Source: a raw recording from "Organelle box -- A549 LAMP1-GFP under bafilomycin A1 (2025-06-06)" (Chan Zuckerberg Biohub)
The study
Live A549 human lung adenocarcinoma cells, endogenously GFP-tagged at LAMP1 (a lysosome marker), were given bafilomycin A1 (5 or 50 nM), which blocks lysosomal acidification, or the vehicle DMSO, and imaged four times starting about 3 h or 20 h later. Each of the six conditions has nine fields in one well; fields may overlap and are not independent replicates.

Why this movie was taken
It is one field of the uninfected 5 nM, 20 h condition (well 02), part of a collection comparing dose and time; it was not chosen for what it shows. Panels: top left, LAMP1-GFP; top right, brightfield, one plane; bottom left, nuclear stain; bottom right, merge (GFP green, nuclei magenta). Only 4 frames, at 20, 21.65, 22.65 and 23.65 h after treatment, so cells can move, divide or detach unseen between them. Spinning-disk confocal, 0.349 µm per pixel. GFP is a maximum projection that may not span the whole cell depth. Fluorescence is reduced in size, with fixed contrast and gamma 0.7; the brightest parts can saturate. Bleaching, drift and focus are uncorrected. Drug was added before filming, so no untreated period is seen.

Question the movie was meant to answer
What do the LAMP1-GFP signal, cell shape and nuclei look like 20 h after 5 nM bafilomycin A1, and do they change over the next few hours?

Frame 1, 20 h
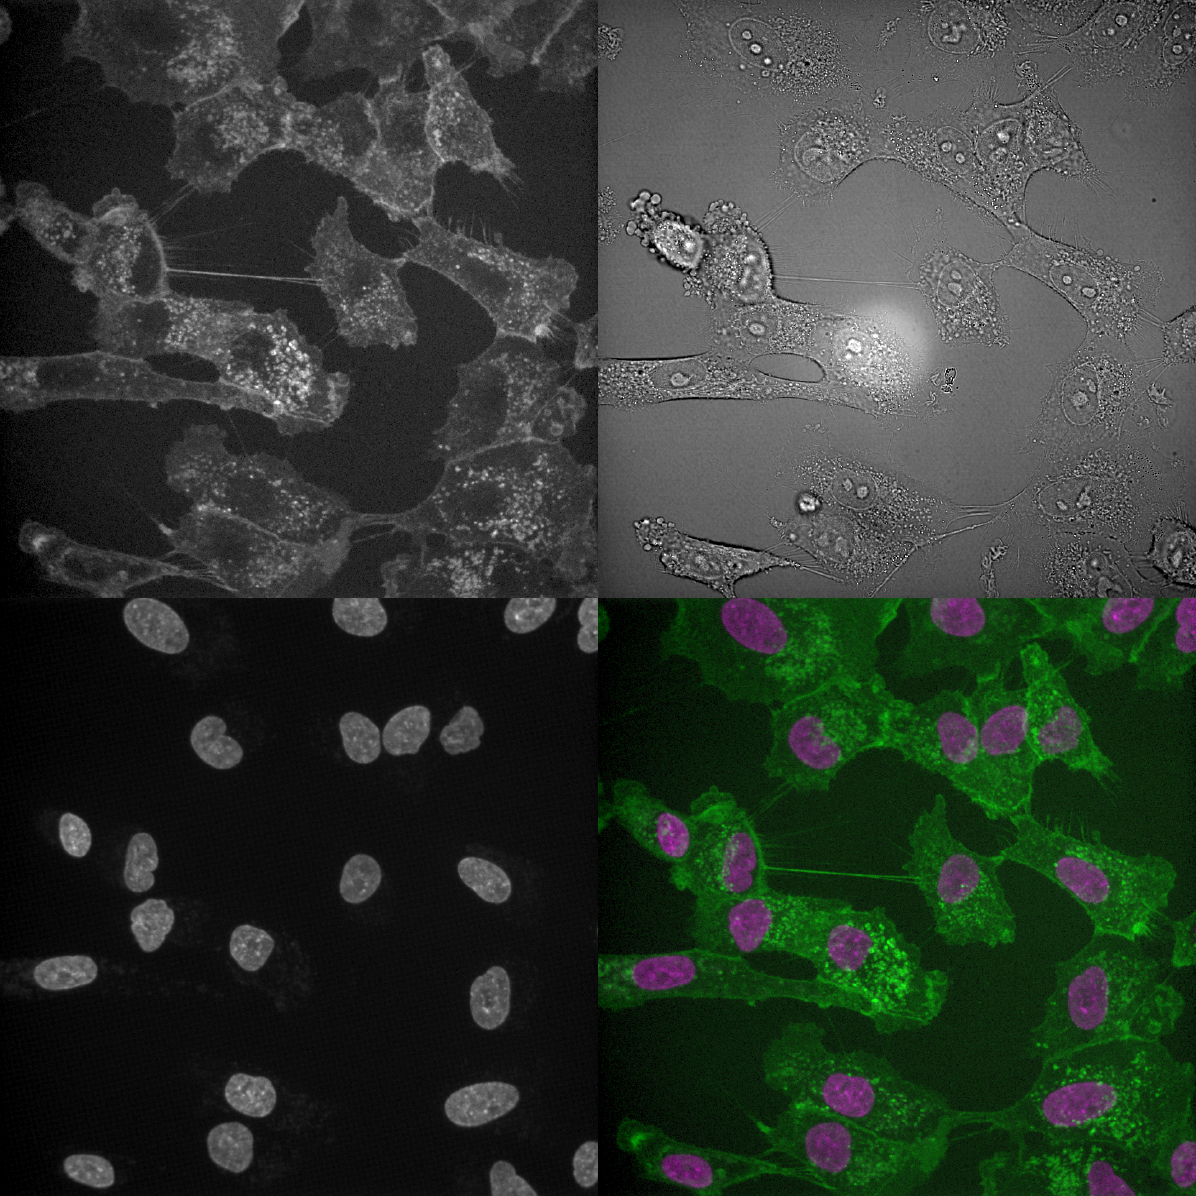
These A549 cells carry GFP on LAMP1, a heavily glycosylated protein of the late endosome and lysosome membrane. Normally the V-ATPase pumps protons into these organelles, activating the hydrolases that digest endocytosed and autophagic cargo. Bafilomycin A1 blocks that pump; in prostate cancer cells, nanomolar V-ATPase inhibitor made LAMP1 organelles larger and more numerous [PMC5703614]. The movie asks how lysosomes and cells look after 20 h at a low dose. GFP reports where LAMP1 is, not pH.

At 20 h most cells are still attached and spread, with LAMP1 in discrete puncta crowded beside the nucleus and thinning outward, and also along cell edges, filopodia-like spikes and a long tether between two cells. A vehicle field of the same age has puncta about twice as prominent over the cell background and fainter edges, and a 50 nM field has weaker puncta and strong edges. The drug therefore probably moves the balance of LAMP1 from lysosomes toward the cell surface, perhaps by lysosome exocytosis or diverted trafficking, though these are single fields. Lysosomal load also differs between cells: one near the centre-left cluster holds brighter, rounder vesicles, about 1.6 µm wide against 1.0 µm in an adjacent cell, while its elongated neighbour has few. Vesicles this bright and wide also occur in vehicle cells, so they need not be drug-swollen.

Nuclei are intact and in interphase, several lobed or indented, with no mitotic or fragmented chromatin. A rounded cell at the left cluster blebs strongly, a sign of cortical contraction or weak adhesion, but its compact nucleus is still whole.

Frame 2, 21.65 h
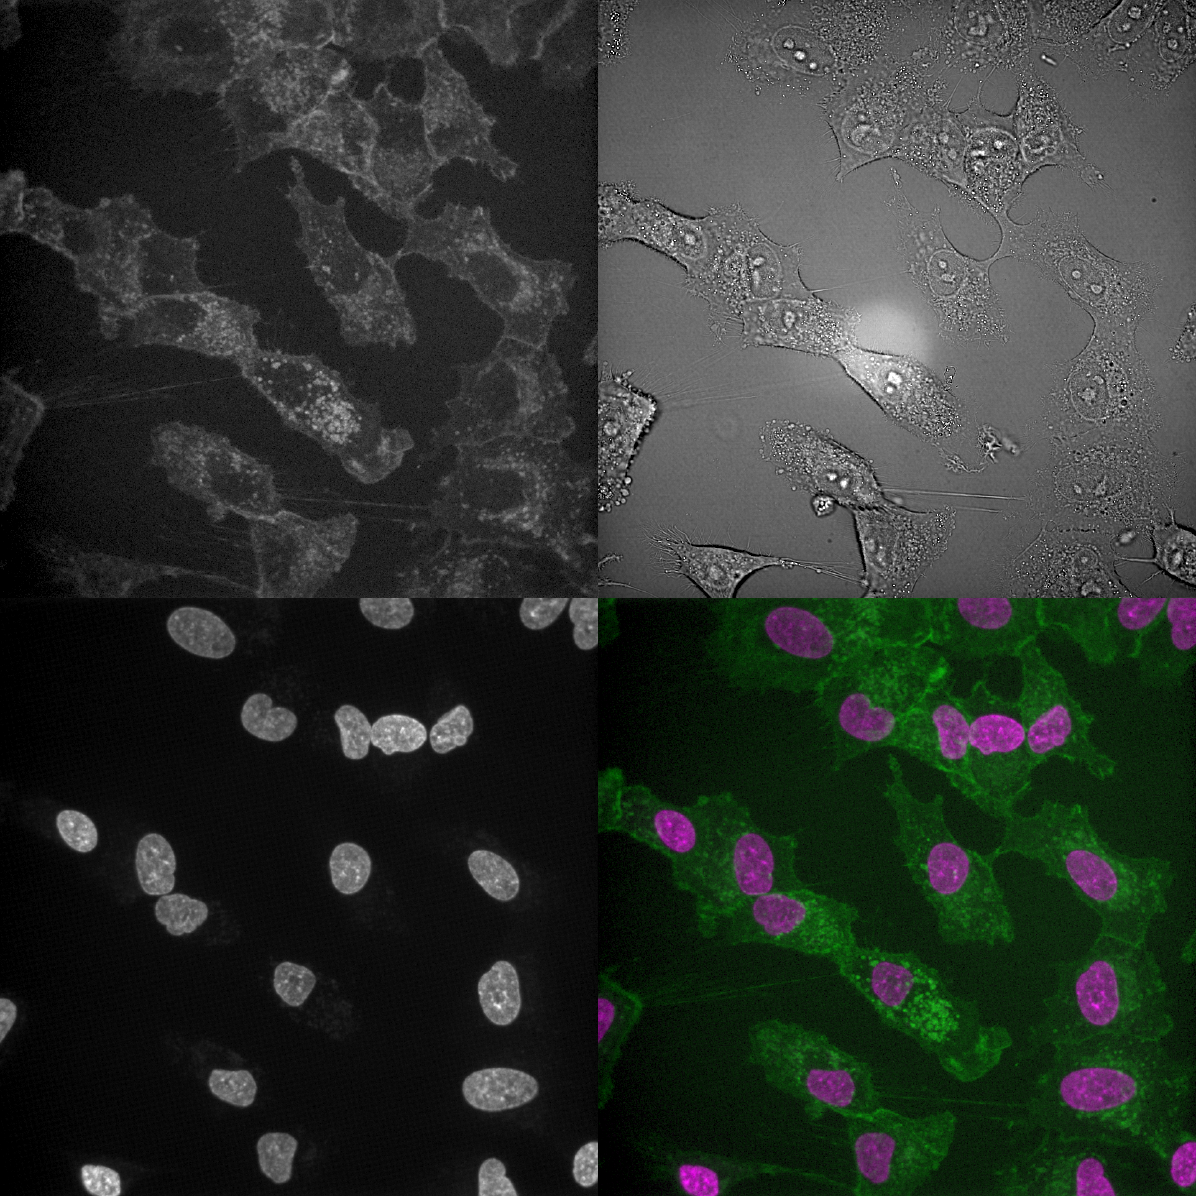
These cells are still moving, gripping and re-spreading, so 20 h of low-dose bafilomycin has not stopped actin-driven motility here. The elongated cell has pulled its long body back to the left edge, where its margin now blebs, leaving thin LAMP1-positive retraction fibres where its adhesions held. The lower pair has also drawn away from its right-hand neighbour along fibres, and the tether across the central gap is reduced to a faint thread.

The rounded, blebbing cell has flattened into the chain of its cluster, so its blebbing was reversible, perhaps part of a contraction and re-spreading cycle.

The vesicle-rich cell has lengthened and its nucleus has moved about 19 µm away from the cluster, with a broad lamella at the far end. Its bright lysosomes remain clustered between nucleus and lamella, so that arrangement persists. LAMP1-GFP is dimmer across the field, but a vehicle field loses a similar fraction over the same interval, which points to bleaching rather than a loss of LAMP1 caused by the drug.

All the nuclei can be matched, reshaped but in interphase, with no visible division or death.

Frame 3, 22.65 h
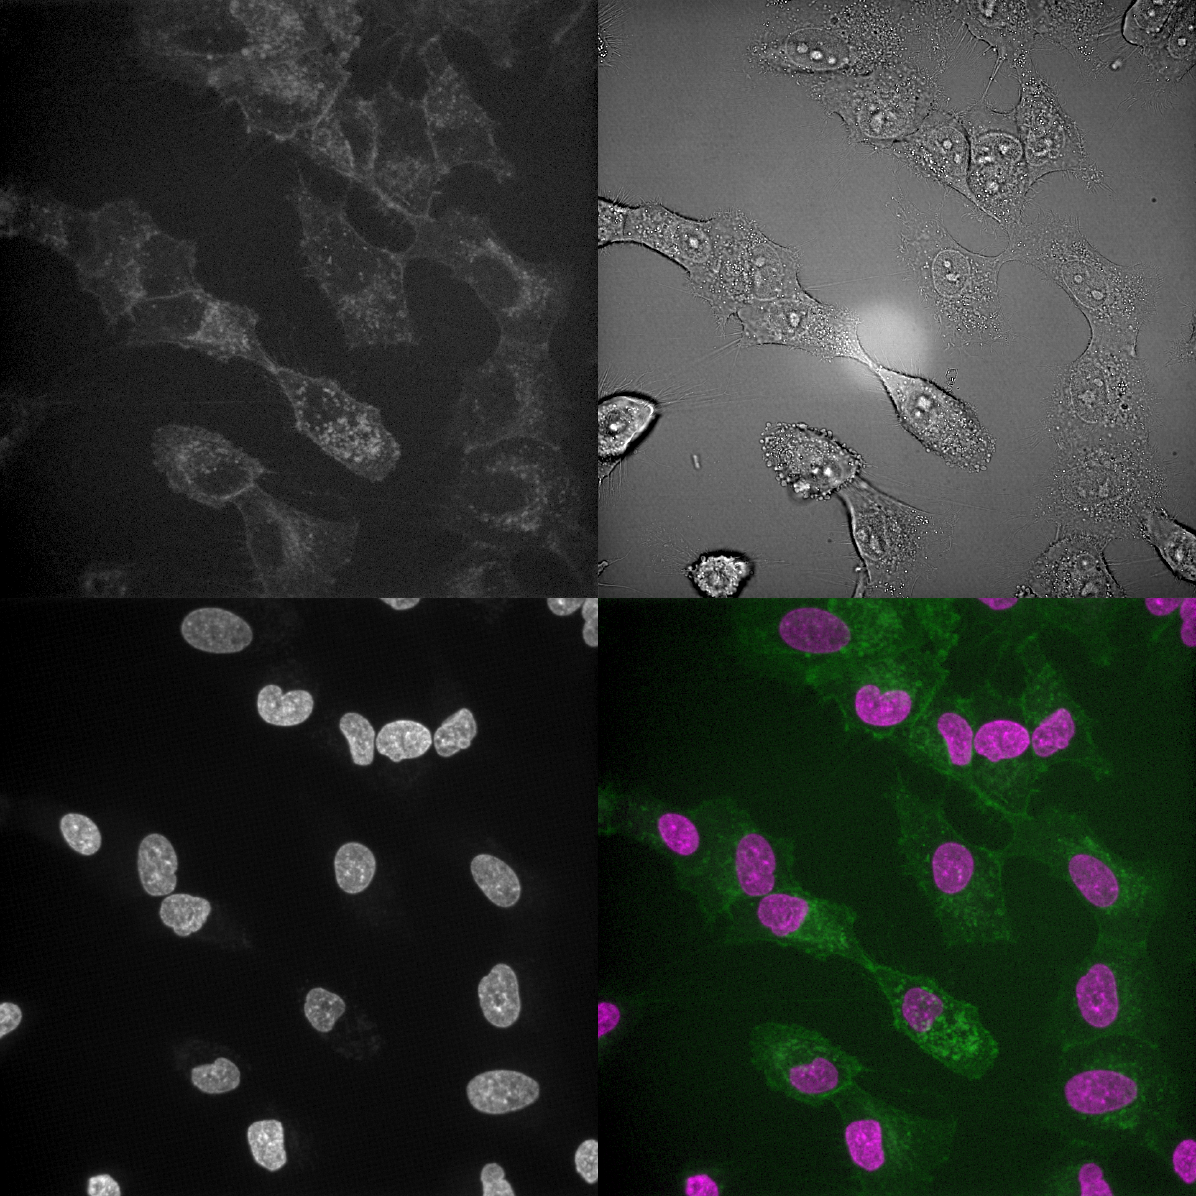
Several cells are now contracting, while the right-hand and central cells stay flat. The bottom-left cell has withdrawn its long processes and rounded into a blebbed body ringed by retraction fibres. The left-edge cell is more compact, and the upper cell of the lower pair has drawn in and blebs along its margin; only faint remnants of its fibres to the right-hand neighbour persist. Actomyosin tension outpacing adhesion probably drives this, and the earlier blebbing cell recovered from a similar state. A vehicle field has cells rounding at the same time point, so V-ATPase block is not required. The bottom-left cell could instead be dying or entering mitosis; its stained nucleus is cut by the edge of the field and settles neither.

The vesicle-rich cell has moved about 14 µm farther from its cluster and lost its broad lamella, becoming a teardrop whose narrow neck still joins the neighbour. Most of its LAMP1 vesicles remain ahead of the nucleus, so their polarised position survives migration.

LAMP1 dims further along most cell edges, again much as in vehicle, so bleaching is the likeliest cause; rounded cells may also rise out of the imaged depth. No division is visible.

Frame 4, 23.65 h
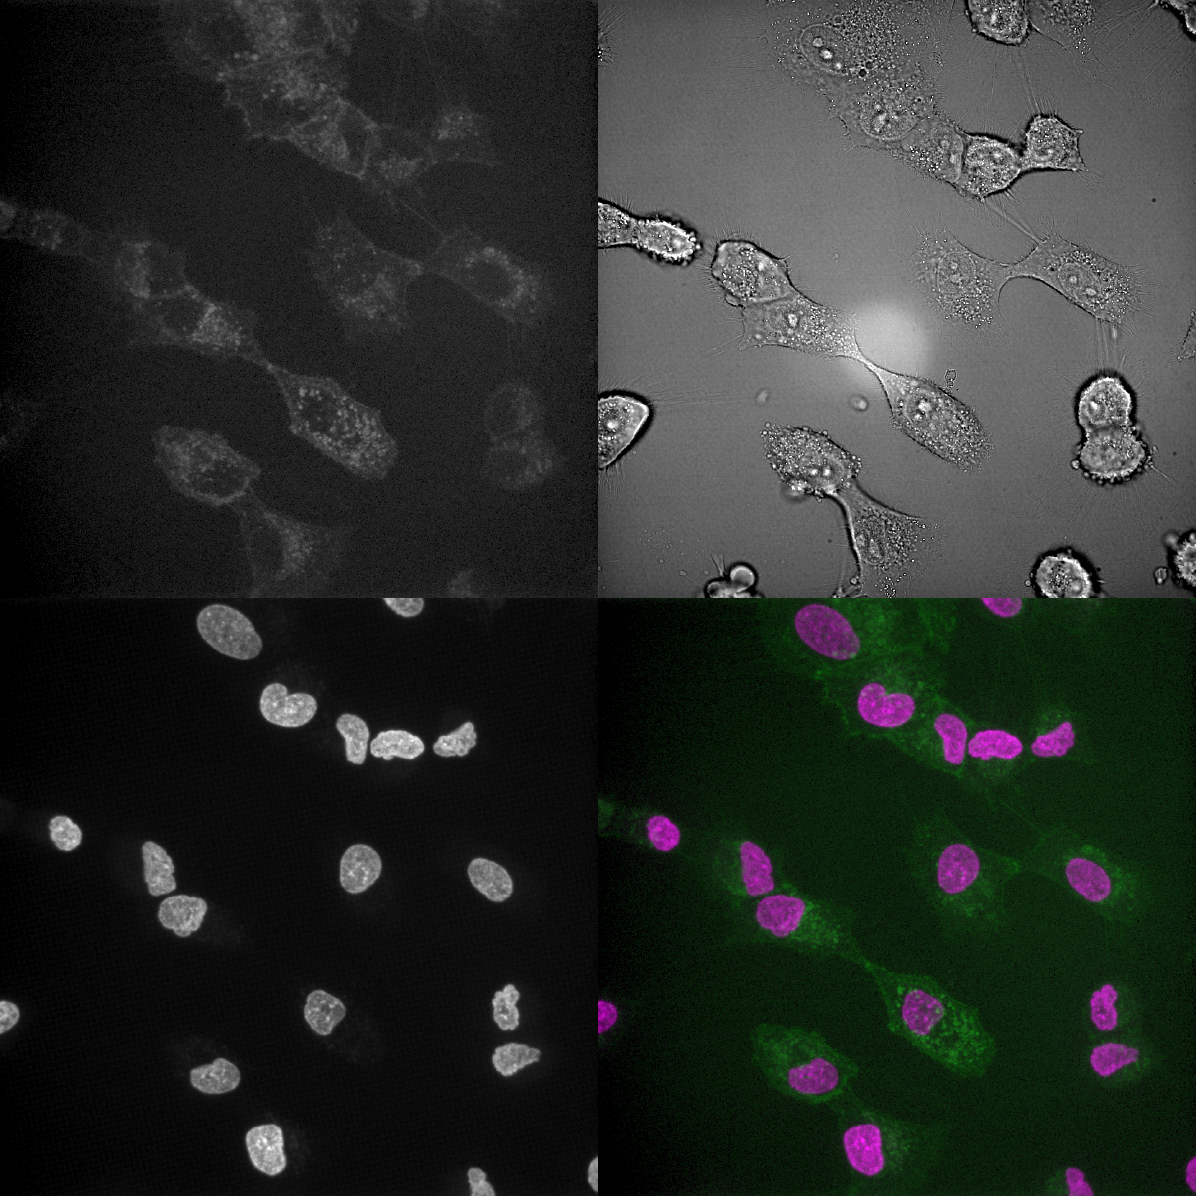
Contraction has now spread to about half the cells in view. The lower two right-hand cells have pulled into a rounded, blebbing pair, leaving retraction fibres to the cell above. The two rightmost cells of the upper cluster, one at the top edge and those at the bottom-right corner have rounded, and the left chain has split as its cells drew in. Actomyosin tension is probably overcoming adhesion.

The nuclei of the right-hand pair halved in outline, from about 284 and 335 to 147 and 159 µm², and crumpled; others in rounding cells shrank by a quarter or more. This probably reflects an envelope that slackens when spreading is lost, since the lamina is folded in rounded cells and smooths as they flatten [PMC10308086]. The rounded pair is not a division: two interphase nuclei preceded it. Early apoptotic condensation is possible, but no nucleus in view is fragmented.

The bottom-left cell now carries large, smooth, round blebs, which could mean a failing cortex or early death. It has slid mostly out of view and its nucleus probably lies outside the field, so its fate is unknown.

The vesicle-rich cell has barely moved and keeps most of its large LAMP1 vesicles beyond the nucleus, without rounding. In a vehicle field nearly all cells round and crumple their nuclei by this time, while a 50 nM field stays flat. Late contraction therefore does not need the drug; stress from imaging or the culture conditions is the more likely cause.

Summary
LAMP1 marks late endosomes and lysosomes, whose V-ATPase normally acidifies them so that hydrolases can digest cargo; bafilomycin blocks that pump. At 20 h most A549 cells were spread and in interphase, with LAMP1 puncta gathered beside the nucleus and a LAMP1 outline on cell edges and a long tether. One cell held larger, brighter vesicles than its neighbours. By 21.65 h cells had migrated, the elongated cell had retracted along LAMP1-positive fibres, and a blebbing cell had re-spread. At 22.65 h the bottom-left cell had rounded and the upper cell of the lower pair was contracting, while the right-hand cells stayed flat. By 23.65 h about half the cells in view had contracted or rounded, including two right-hand cells, the two rightmost cells of the upper cluster and part of the left chain; the right-hand pair's nuclei halved in outline and crumpled. Actomyosin tension probably outpaced adhesion. LAMP1-GFP dimmed throughout. No division was visible, and no death could be confirmed; the blistered bottom-left cell left its nucleus out of view.

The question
The movie answers this partly. At 20 h LAMP1 is punctate and perinuclear with a clear surface pool; most cells are flat and nuclei are intact. Beside a vehicle field the puncta are about half as prominent over the cell background, and a 50 nM field is weaker still with strong edges, so bafilomycin probably shifts LAMP1 from lysosomes toward the surface in a dose-dependent way. These are single fields in single wells. Over the next hours shape changes clearly: retraction and re-spreading by 21.65 h, isolated contraction at 22.65 h, and widespread rounding with nuclear crumpling at 23.65 h. The vehicle field rounds even more by then and the 50 nM field stays flat, so the drug is not needed for this; imaging or culture stress is more likely. LAMP1-GFP signal falls by about half both here and in vehicle, as bleaching would produce, so it is not evidence of protein loss. Acidification itself was not measured.

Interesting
1. One cell keeps bright LAMP1 vesicles, mostly on the far side of the nucleus from its neighbour, while it moves and narrows. They are wider than those of an adjacent cell (about 1.6 against 1.0 µm) but within the range of vehicle cells. It may therefore be less affected by the drug, express more LAMP1-GFP, or carry more undigested cargo. This rests on one cell. A pH probe, a cargo-degradation assay and per-cell vesicle sizing against DMSO would test this.

2. Blebbing at 20 h reversed by 21.65 h, yet later rounding came with crumpled nuclei, and also occurred in vehicle. Rounding may release tension on the envelope, or begin apoptosis. The shape change is certain; its cause is not. Finer time-lapse with a caspase reporter, a ROCK inhibitor, and unexposed DMSO and treated fields imaged only at the end would separate these.

3. LAMP1 lines cell edges, a tether and retraction fibres, suggesting a plasma-membrane pool supplied by lysosome exocytosis or diverted trafficking. Edges also carry some LAMP1 in vehicle, but look stronger relative to puncta with drug, most of all at 50 nM. Location is fairly sure, origin a guess. Surface staining of unpermeabilised cells with a LAMP1 luminal-domain antibody, across doses and replicate wells, would test it.

